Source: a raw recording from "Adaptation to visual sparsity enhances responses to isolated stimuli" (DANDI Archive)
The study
The authors ask how neurons of the Drosophila motion-vision pathways adapt to stimulus sparsity, that is, whether contrast changes are rare and isolated or dense. They image genetically targeted optic-lobe neurons by two-photon microscopy in living, head-fixed flies viewing light and dark patterns.

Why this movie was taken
It is one of many recordings, made to compare responses of ON and OFF pathway cell types; it was not chosen for what it shows and may be uneventful. A SPARC-labelled subset of direction-selective T4/T5 neurons expresses GCaMP6f (brighter = more calcium; nSyb-PhiC31, R59E08 SPARC-I-GC6f, R42F06) in a female aged 2-7 days. One plane. Top: background-subtracted fluorescence. Bottom: difference from each pixel's clip median (grey none, white brighter, black dimmer). The clip is the first minute of 17 min: 195 frames, each averaging 4 raw frames, about 0.31 s apart at the stated 13 frames/s (the file also carries a rate of 3). Stimuli, their times and the scale are not recorded. Smoothing and averaging hide fast or fine changes; speckle is photon noise, paired black and white edges may be tissue motion, and faint stripes may be stray stimulus light.

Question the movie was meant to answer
Do the labelled T4/T5 neurons change calcium during visual stimulation, and where and when?

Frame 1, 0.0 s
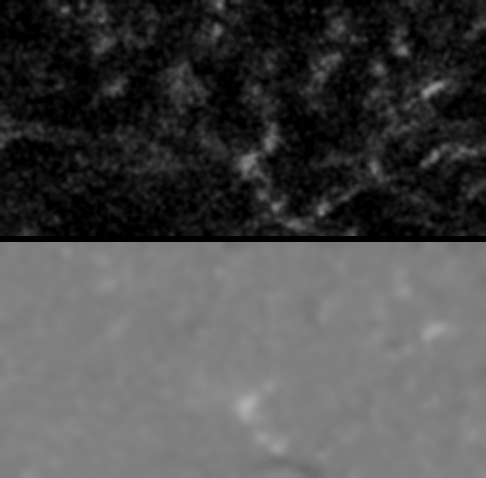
The labelled cells are T4 and T5, the fly's first strongly direction-selective neurons in the motion pathway. In other work, T4 dendrites in the medulla collect input about brightening edges, T5 dendrites in the lobula collect input about darkening edges, and each axon ends in one of four lobula plate layers according to its preferred direction. Each cell compares signals from neighbouring points of the eye, so its calcium should rise when an edge of the right polarity moves the right way through its small receptive field. The experiment probes whether those responses depend on contrast changes being rare or dense.

SPARC labelling leaves most cells dark, so the plane holds thin, beaded neurites and separate hazy patches, probably axons, terminals and dendritic tufts cut at different depths; T4 cannot be told from T5 here. Most of this tissue is near its median calcium level. A central swelling, the beads on the neurite leading away from it, and a short segment on a separate neurite already stand above their medians, so a few processes may be active now or decaying from earlier activity. The dark curved edge beside the beaded neurite suggests that slight tissue displacement contributes, and without stimulus times no visual cause can be assigned.

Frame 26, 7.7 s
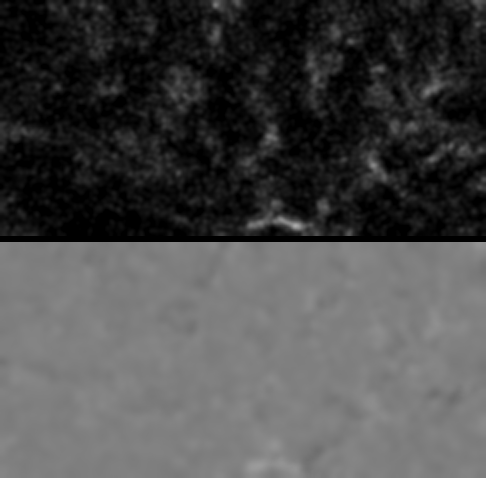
One labelled T4/T5 process gives a strong, brief response, then the cells settle near their usual calcium level with nothing shared across the population. The short oblique segment rises from modestly raised to among the brightest structures in the plane within 0.6 s, loses most of that by 1.2 s and is near its median by about 2.2 s, all in place. That is a time course GCaMP6f could report after a short burst of input to one direction-selective cell. The central swelling and its beads, bright at the start, fall in place to near their medians within about 0.9 s, as expected at the tail of an earlier calcium rise.

Movement explains these two poorly, because sideways shifts of the tissue are tiny, but it remains possible for the arched neurite. The dark curve I called an edge earlier is that neurite itself, dim at the start and bright by 0.9 s, just as the swelling fades. It then waxes and wanes weakly, with peaks near 0.9 and 3.4 s, and is close to its median at 7.7 s, so small repeated shifts in depth seem likelier than repeated firing. The hazy patches stay near baseline.

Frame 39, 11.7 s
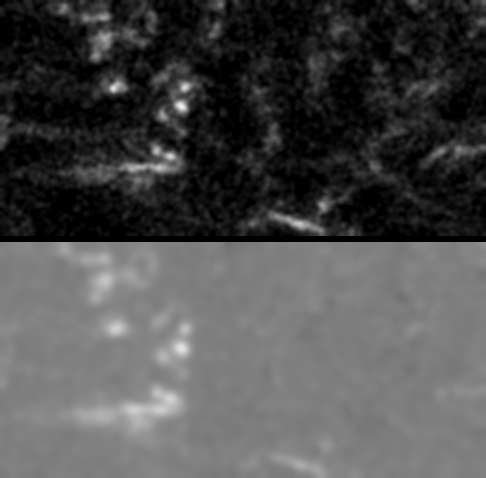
A local group of T4/T5 processes has probably just fired, the strongest candidate response so far. Between 11.1 and 11.7 s, a horizontal neurite, the round swellings near its end and a second cluster beyond them rise from near median to among the brightest structures in the plane. Several swellings emerge where a dim hazy patch sat before, so that patch probably included their resting fluorescence. Beads joined to a neurite suggest an axon filling its presynaptic boutons with calcium; the separate cluster could be another branch or a second cell with a similar preferred direction.

Movement explains this less well: the neighbouring vertical neurite barely shifts, and no dark partner matches the gain. A slight focus change remains possible, because the arched neurite simultaneously loses one limb. That neurite had brightened at 8.3–8.9 s and fallen by 9.8 s, and a distant oblique process peaked weakly near 11.1 s, so any activity is staggered across cells, as local motion passing through different receptive fields could produce.

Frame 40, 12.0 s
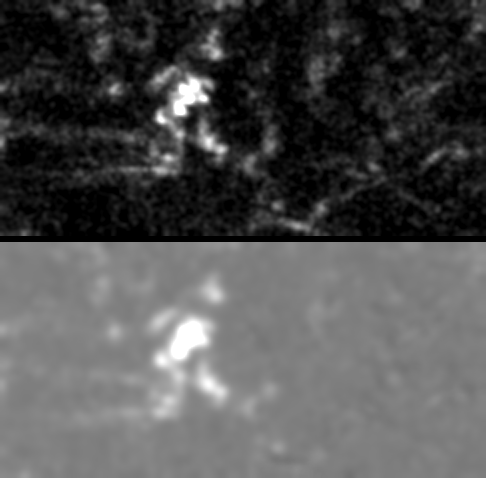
The bouton-like cluster beyond the horizontal neurite now carries the strongest signal so far, probably calcium filling a T4/T5 axon terminal. Its separate swellings brighten and merge within 0.3 s, and a neighbouring beaded branch and a patch above it emerge from near median. A thin link now joins the neurite's bend to the cluster, favouring one axon with its terminal over two cells, though overlapping processes could look the same.

The neurite itself dims, as does the group of swellings off to one side. Thin axons can clear calcium quickly, but a depth shift could also carry them out of focus while bringing the terminal in. The distant oblique process shortens and gains a dark edge, and a faint branch near it sharpens, so I underrated movement in my last note. Real activity remains plausible because the gain is large and local, but its size and apparent spread from axon to terminal are uncertain.

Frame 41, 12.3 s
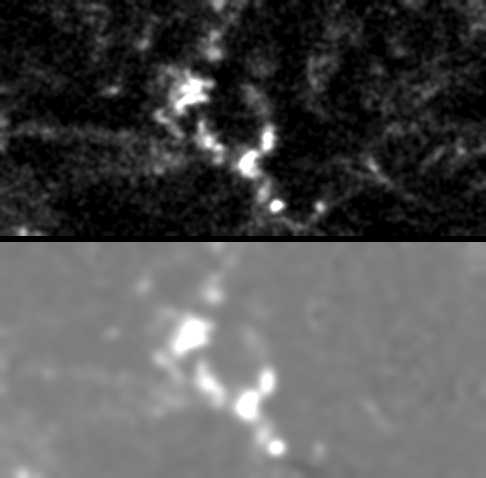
A second set of T4/T5 processes now lights up beside the first, probably from a calcium rise in a neighbouring axon's boutons, although a focus change contributes. Within 0.3 s the central swelling, the process arching above it and the beads below go from faint to among the brightest structures. They were already visible in the same places at 12.0 s, so sideways drift alone cannot explain the gain.

The bouton-like cluster stays bright but changes outline, while the horizontal neurite blurs into haze and a distant process sharpens at a new angle. Those changes favour a shift in depth. The thin link no longer reaches the neurite's bend, which weakens my case for one axon and its terminal.

Voltage should cross an arbor this small in far less than 0.3 s, so the step from cluster to beads suits either cells with offset receptive fields driven in turn, or tissue moving through focus, better than a signal travelling along one axon.

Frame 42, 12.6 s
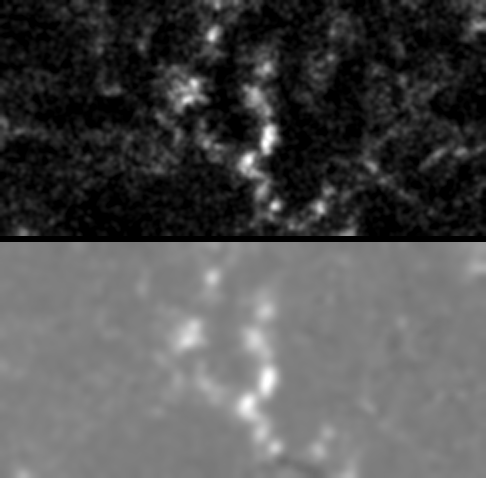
The activity candidate moves on again: the first bouton-like cluster loses much of its signal within 0.3 s, while the process arching above the central swelling brightens along its upper limb. The cluster and the beaded branch beside it dim together without moving sideways, as expected if calcium is being cleared from terminals of the same or similarly tuned T4/T5 cells. A drop this large in one step is quick for GCaMP6f but possible after a brief rise; slipping out of focus would look the same.

The central swelling and lowest bead also weaken while the limb above gains new swellings, so I grouped them too readily as one axon's boutons. They may be overlapping cells driven in turn, probably by local motion crossing neighbouring receptive fields, or one tilted process passing through focus. Weak gains in beads across the gap, next to a darkened thin process, keep tissue movement in play. Only a repeat of this order would separate the two.

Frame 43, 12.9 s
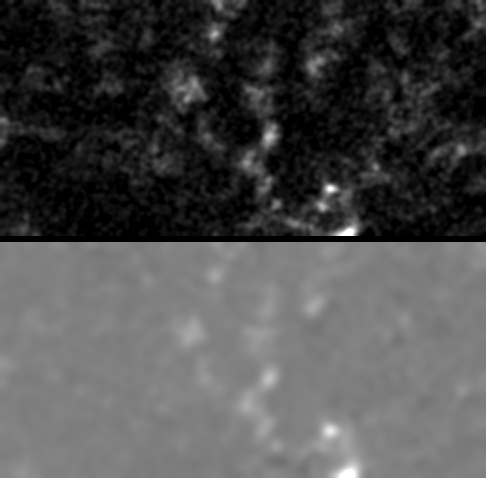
The activity candidate has now crossed the gap: a process at the plane's edge becomes its brightest structure, and the upper of two nearby beads brightens, while the arched process, central swelling and beads below all dim in place. The weak gains across the gap that I linked to movement at 12.6 s may therefore have been the start of this rise.

The order since 11.7 s runs one way, from the horizontal neurite and first cluster to the central processes and then across the gap. In other work, T4/T5 terminals map visual space across the lobula plate, so an edge sweeping the eye could drive neighbouring cells in turn, with GCaMP6f fading behind it.

Tissue tilting through focus could produce the same sequence. The lower bead of the pair dims slightly, the previously dark thin process regains signal, and the edge process could partly have slid into view. A patch near the arch's upper limb also brightens, so the advance is not a clean front.

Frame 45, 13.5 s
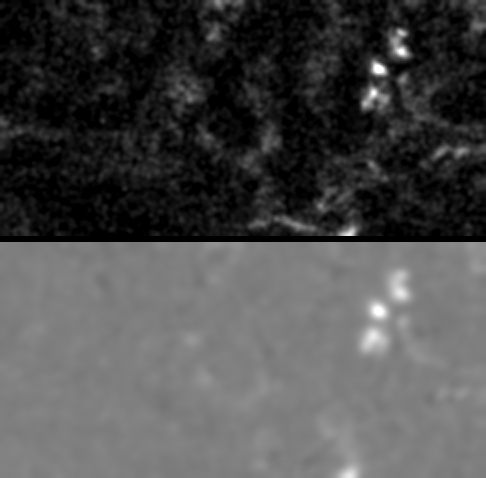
A new T4/T5 terminal has probably just fired, the best evidence for calcium so far. Three groups of bouton-like swellings beyond the gap rise from near median at 13.2 s to the brightest structures in the plane by 13.5 s. An oval swelling beside them brightened a step earlier, then faded as a thin, curved neurite came up in its place; that neurite could be the supplying axon, but no join is visible.

Focus alone explains this poorly. The thin process near the plane's edge, darkest at 13.2 s, is sharp and near its median again, and most other neurites sit near theirs, so the tissue looks close to its usual depth just as the boutons light up. A local shift is still possible.

The central processes and paired beads fade and the edge process weakens, so the activity candidate has advanced again in the same direction. That fits a moving edge driving neighbouring cells in turn, though unlabelled stimulus times leave it a guess.

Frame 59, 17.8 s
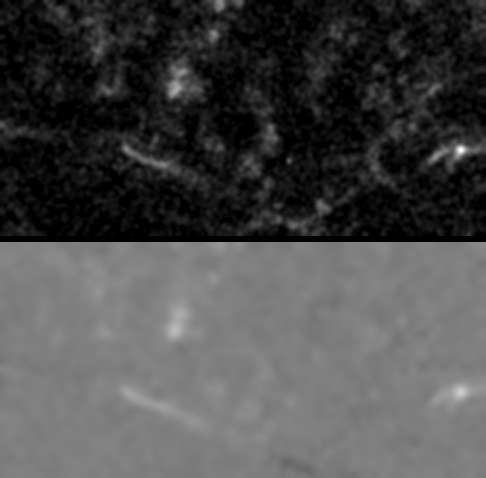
The terminal beyond the gap completes a convincing calcium transient, then the labelled cells fall quiet. Its swellings peak by 13.8 s, joined by one at the plane's edge, are already falling at 14.2 s, and fade together in place to near their medians by about 15.7 s, losing half their excess in roughly 0.7 s. That shared time course suits GCaMP6f reporting a short burst of input to one T4/T5 axon, or to several similarly tuned ones. Neighbouring neurites stay close to baseline apart from a brief, weak flicker in the central swelling and its lowest bead at 14.8–15.1 s, so focus drift is a poor explanation. The curved neurite is lost as the boutons peak, weakening my guess that it supplies them.

Little rises at 16.3–17.2 s, as if no suitable motion was crossing these receptive fields. At 17.8 s an oblique neurite and a bouton-like patch above it brighten together, back on the side where the earlier sequence began, perhaps the start of a second response. A distant process, slightly raised since 15.1 s, also gains. Movement remains possible for these: a thin neurite between them changes shape and another darkens.

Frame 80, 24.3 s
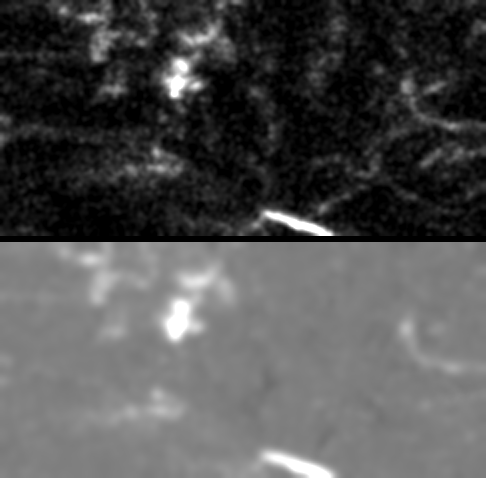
A group of T4/T5 processes has probably fired together, one of the largest rises so far. The rises I flagged at 17.8 s led nowhere: the oblique neurite and bouton-like patch fade by about 20 s, and the distant process declines over several seconds, slow for one GCaMP6f transient, so sustained input or a focus change fits it better. After a quiet stretch, that same patch becomes a cluster of intense swellings, mostly within the 0.3 s before 24.3 s, as expected if calcium fills a terminal. These are the boutons that rose at 17.8 s, set beside those that led at 12.0 s, so the patch probably holds at least two terminals. A neurite below, at the plane's edge, rises with them.

The horizontal neurite of 11.7 s and the branched group beyond it also return in nearly the same pattern, so the same cells have probably been driven again about 12.6 s later. This time they rise with the cluster and not before it. The edge neurite, visible but below its median until 23.7 s, shines in the same place while the thin neurites across the gap largely keep their form, so calcium entry explains this better than drift. Faint oblique neurites that come and go at 23.4–23.7 s do suggest a small depth change. The hooked process across the gap, rising since about 22 s, started earlier and is probably separate.

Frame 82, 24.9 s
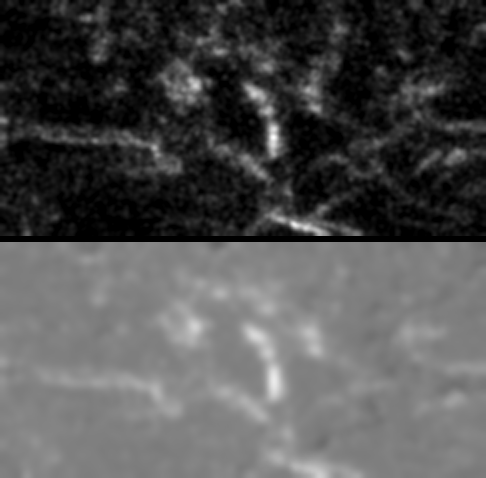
The T4/T5 signal passes from the bouton-like patch to a central process, in the same direction as 12.0–12.6 s but not through quite the same boutons. The patch and the edge neurite drop by 24.6 s, just as the upper limb of the central process begins to rise at its lower end. By 24.9 s that limb is bright along its length, while the swelling and lower beads that shone at 12.3 s gain little; an oblique branch below it and a patch beyond it have brightened too. An edge driving neighbouring receptive fields in turn, with calcium clearing behind it, would give this handover.

Within the patch the bright swellings of 24.3 s dissolve into a round haze that now resembles the weaker tail of the 12.0 s cluster, so one terminal may be clearing as its neighbour is driven. A second horizontal neurite, parallel to the one that led at 11.7 s, brightens up to its bend. It is a separate process, so it says nothing against the earlier order.

A depth shift may contribute, because the hooked process loses its hook as the others change. Recurring tissue movement could repeat an order as well as a stimulus can, so I was wrong that a repeat alone would separate the explanations.

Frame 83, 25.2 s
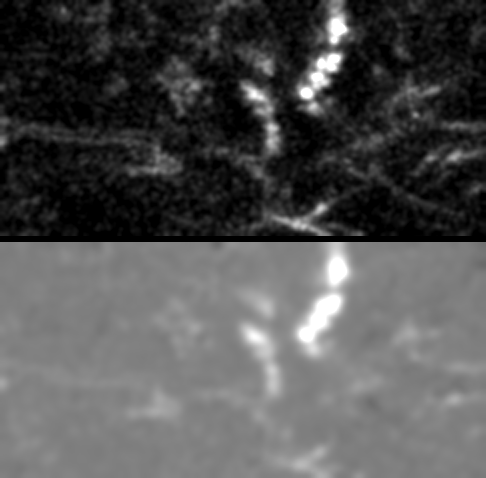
A T4/T5 axon terminal across the gap has probably just fired, with one of the strongest local rises so far. A chain of bouton-like swellings, running from the plane's edge toward the central process, goes from faint haze to intense brightness within 0.3 s. The swellings rise together, as expected if spikes or graded depolarization open calcium channels along one terminal, although two overlapping cells are possible. It is a different terminal from the one that fired at 13.5 s. The patch flagged at 24.9 s lies at the chain's inner end, so it may have been the start of this rise.

The bouton-like patch and the horizontal neurite keep dimming, and the central process weakens mainly along its lower limb. The advance from patch to central process to the far side runs the same way as at 12.0–12.9 s, which suits local motion crossing neighbouring receptive fields, though largely through other boutons.

The bead beside the edge neurite doubles in the same step and the oblique link beyond it sharpens, so that cell may be firing too, or coming into focus. Focus may also sharpen the chain, but such a large, confined gain favours calcium entry.

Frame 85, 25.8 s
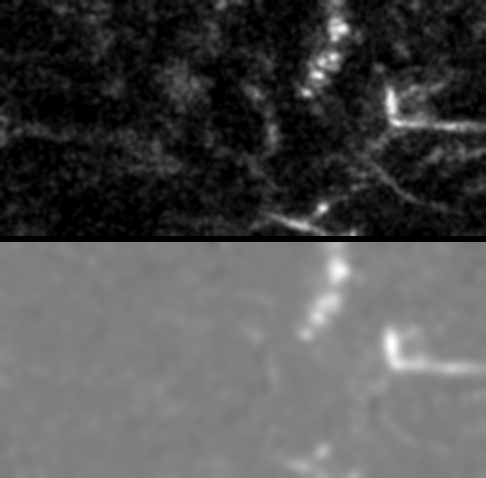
The T4/T5 terminal across the gap is probably clearing calcium after a brief burst of input. Its swellings stay near their peak through 25.5 s, then fade together by 25.8 s, still in place and still resolved as separate boutons. Pumps and buffers removing calcium would give this, whereas lost focus should have blurred them, so the case for a real transient at 25.2 s is stronger. The central process started earlier and is already nearly at its median, having fallen over two steps.

A sharply bent neurite farther along comes up within 0.3 s as the terminal fades, extending the one-way order and fitting another cell driven in turn. Calcium alone explains it less well: it appears crisp where there was only diffuse haze and a faint stretch of its horizontal limb, and a thin oblique neurite below sharpens in the same step. Tissue moving in depth probably contributes, perhaps returning the hooked process lost at 24.9 s. The stable bead beside the edge neurite argues against a large sideways shift.

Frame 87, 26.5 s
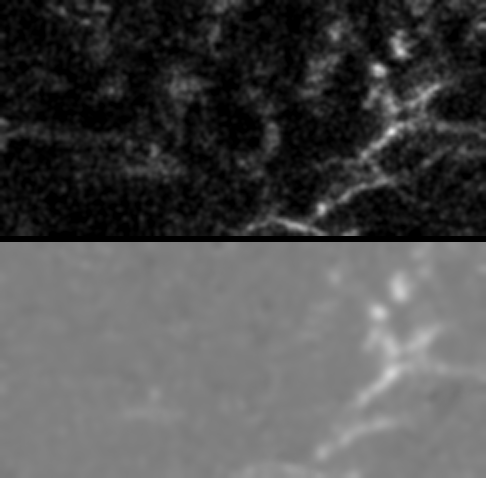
A branched T4/T5 arbor across the gap is probably filling with calcium, and the terminal that fired at 13.5 s is starting to respond again. At 26.2 s the signal runs from the sharply bent neurite through an oblique branch and zigzags down to the beaded neurite. These branches follow the same course they hold at rest, faint but visible, so the plane need not be at a new depth: extra signal along an existing arbor is enough. By 26.5 s the bent neurite's upright limb has given way to a forked tuft and its horizontal limb is faint, a change of outline that overlapping cells fading and rising in turn, or a small focus shift, could give. The stationary bead beside the edge neurite rules out a large sideways shift.

The chain of boutons that fired at 25.2 s keeps falling at about the pace it set by 25.8 s, so clearance still suffices, although its swellings no longer stand apart.

Two bouton-like swellings above the tuft, faint at 26.2 s, are the clearest calcium candidates. They sit at the same sites, and in the same pattern, as the terminal of 13.5–14.2 s. The one-way order therefore ends on the same boutons about 13 s later, which favours cells driven again in turn, though more weakly, as a repeating stimulus could do.

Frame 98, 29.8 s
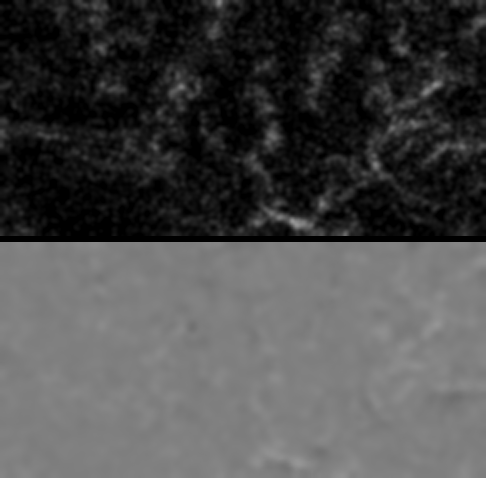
The T4/T5 arbor across the gap is probably clearing calcium after a real response. The two bouton-like swellings above the tuft peak at 26.8 s, and the process at the plane's edge that answered at 12.9 s brightens again with them, weaker than before. The lower beaded neurite drops first, by 27.1 s, while the branch point holds its signal and a separate oblique segment keeps gaining until about 27.4 s. The tuft, its swellings and these brighter parts then fade largely in place over about 2 s, nearing their medians by 29.2 s. That is slow for GCaMP6f after a single brief burst, so some input may have continued, and the lower neurite may belong to another cell.

The zigzag course stays visible as the excess signal disappears, as expected if this arbor was in the plane throughout and only its calcium changed. Small shifts persist, since the branch near the old junction looks more curved by 29.8 s.

No other process clearly fires. The one-way sequence again ends in quiet, roughly 13 s after its first ending, which fits a repeated stimulus, though its timing is unknown.

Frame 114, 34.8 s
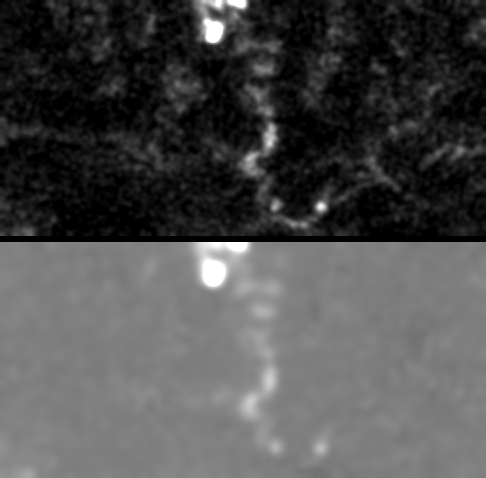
Two T4/T5 responses probably follow one another after about 3 s of quiet. The edge neurite brightens slightly at 33.2 s, then by 33.5 s shines intensely together with its bead, as expected if calcium fills an axon and bouton. The bead I described as lying beside this neurite now looks continuous with it. Both hold until 33.8 s, then the neurite fades in place to near its median by 34.5 s while the bead, slower, is still raised at 34.8 s. Most neighbouring processes change little, so calcium entry explains this better than a depth shift.

By 34.8 s the central process is raised along its length, with the swelling and lower bead that shone at 12.3 s, so these cells have probably been driven again. Swellings at the plane's far edge, previously dim haze, become its brightest structures. A faint ladder of patches, appearing at 34.5 s, lies between them, so they may share an axon, though no clear join is visible.

The bouton-like patch, which rose before the central process in both earlier runs, is still quiet, so it is probably separately driven and the order is not fixed. This start, about 9 s after the last large group rise began, also weakens my idea of a fixed 13 s repeat; different motion could recruit a different sequence.

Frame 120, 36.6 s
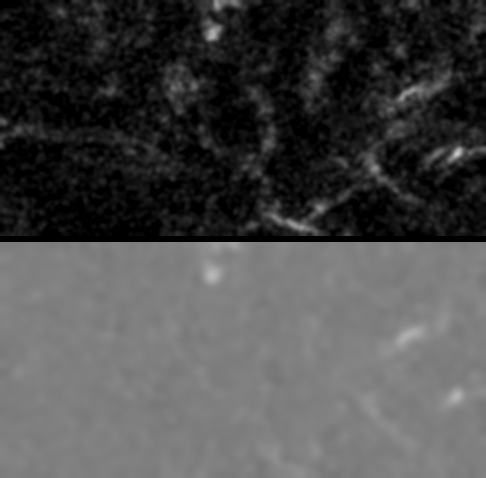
The T4/T5 cells that answered at 12.0–12.3 s probably respond again, in the opposite order, and then clear calcium. By 35.1 s the central process brightens further and a second limb meets it at the swelling, redrawing the same Y. Only now does the bouton-like patch rise, in nearly the outline it had at 12.3 s, with the upper horizontal neurite and a curved, beaded branch beside the far-edge swellings. At 12.0 s the patch led and the central process followed; this time the central process came first. Similarly tuned cells should prefer one direction, so a simple edge crossing them the same way each time does not explain both orders; other motion paths, or stimuli reaching each cell separately, could. Most of this signal fades over about 0.9 s, largely in place, as GCaMP6f would after brief input; the far-edge swellings, falling since 34.8 s, decay more slowly and one stays slightly raised.

Depth may also shift: between 35.4 and 35.7 s the curved edge neurite gives way to a straight one that passes the bead. The bead instead joins an oblique neurite by 36.6 s, so I probably linked it to the edge neurite wrongly.

Two short distant segments strengthen between 35.7 and 36.6 s. They may be a new weak response, but a thin branch sharpens beside them, so focus could explain both.

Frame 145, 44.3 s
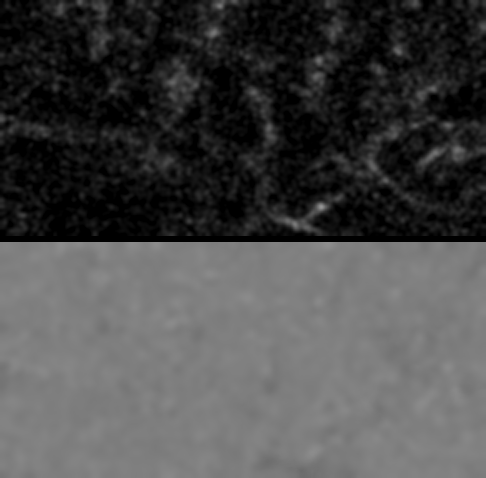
One T4/T5 terminal, or a few overlapping ones, has probably fired strongly and recovered, with only weak activity elsewhere. A chain of bouton-like swellings at the plane's far edge, a hooked process below it and a weaker patch beyond go from haze at 41.5 s to intense brightness at 41.8 s and are near their medians by 43.1 s, a rise and clearance GCaMP6f could report after a brief burst of input. The swellings form the pattern that rose beside the horizontal neurite at 11.7 s and again at 24.3 s, so this is probably the same terminal driven a third time, now without the horizontal neurite, the nearer patch or the central process. Its neighbours keep their course, so calcium entry explains this far better than movement.

Just behind it, at 42.2–42.5 s, the bead, the oblique link and a wavy branch across the gap brighten weakly and fade, perhaps a second cell given less input, although a focus change could sharpen them.

The two distant segments separate in time: the oblique one peaks near 37.5 s and is quiet by 40.6 s, while the other peaks at 39.4 s and declines over several seconds. A single shared focus shift now looks less likely, but sustained input to the second remains a guess. By 44.3 s nearly all the labelled processes are near median.

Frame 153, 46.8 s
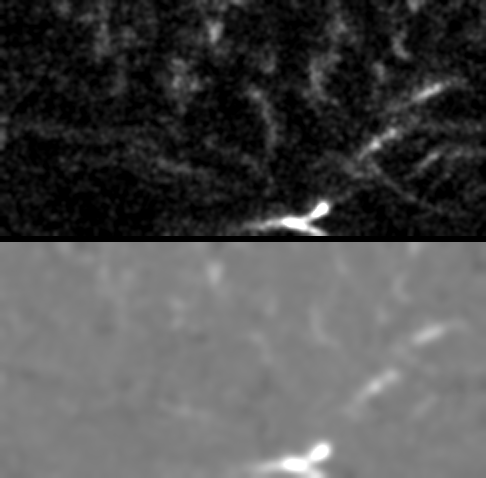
A run of T4/T5 cells probably fires in turn after a quiet interval, opened by the terminal that fired 4 s earlier. The far-edge boutons of 41.8 s leap from haze to intense brightness at 45.8 s in almost the same pattern and have cleared by 46.5 s, quick but possible for GCaMP6f. An oblique neurite segment across the plane rises with them and holds its signal, so its input probably lasted longer. At 46.2–46.5 s a second segment, nearly in line with the first and perhaps on the same axon, brightens, as do a short curved process and, weakly, the boutons that fired at 13.5 s. The edge neurite and bead follow, becoming the strongest signal by 46.8 s.

Faint neurites keep their course, so calcium entry explains this better than a focus change. Repeated rises of one bouton set, each fading in place, are also hard to get from drift. At 33.5 s the edge neurite led and at 24.3 s it rose with the far-edge boutons; now it comes a second after them, which weakens the idea of a fixed sequence and suits motion taking a different path. Bead and edge neurite light as one Y while a faint link still runs from the bead to the oblique neurite, so I was probably wrong at 36.6 s to separate them.

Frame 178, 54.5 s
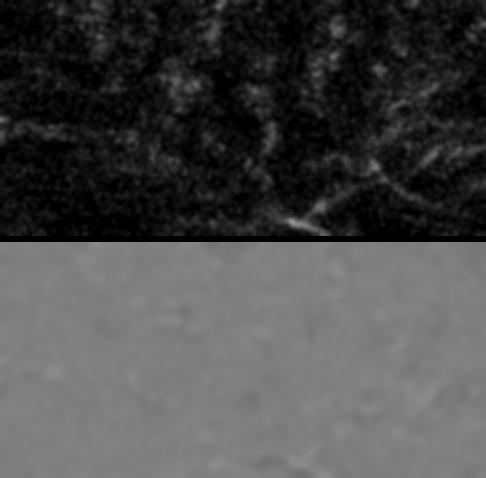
The T4/T5 cells that fired in turn clear their calcium, a last brief response passes, and the labelled population settles into its longest quiet spell of this half of the clip. The bead and both oblique segments lose most of their excess signal by 48.0 s, in place, as GCaMP6f would after brief input, and the bead is near its median by 49.2 s. The edge neurite falls faster at first but keeps roughly 40% of its excess at 48.0 s and stays modestly raised until about 50.5 s. At 33.8 s the bead was the slower one, so the lag is not a fixed property of either part.

At 47.7 s the oblique neurite that rose at 17.8 s stands out again for a single step. At 48.0 s the bouton-like patch beyond it gains a few spots, much as the two rose close together before. They may be the weak tail of the sequence, reaching cells on the side where it began, but so short an appearance could also be a passing focus change. A short oblique segment and a spot at the plane's edge are slightly raised until about 50.5 s. None grows into a clear response.

At rest, the edge neurite, bead and oblique link persist as one branched course, supporting a join. Yet the link stayed faint while the other two shone, so either calcium was confined to part of one cell or two cells overlap here.

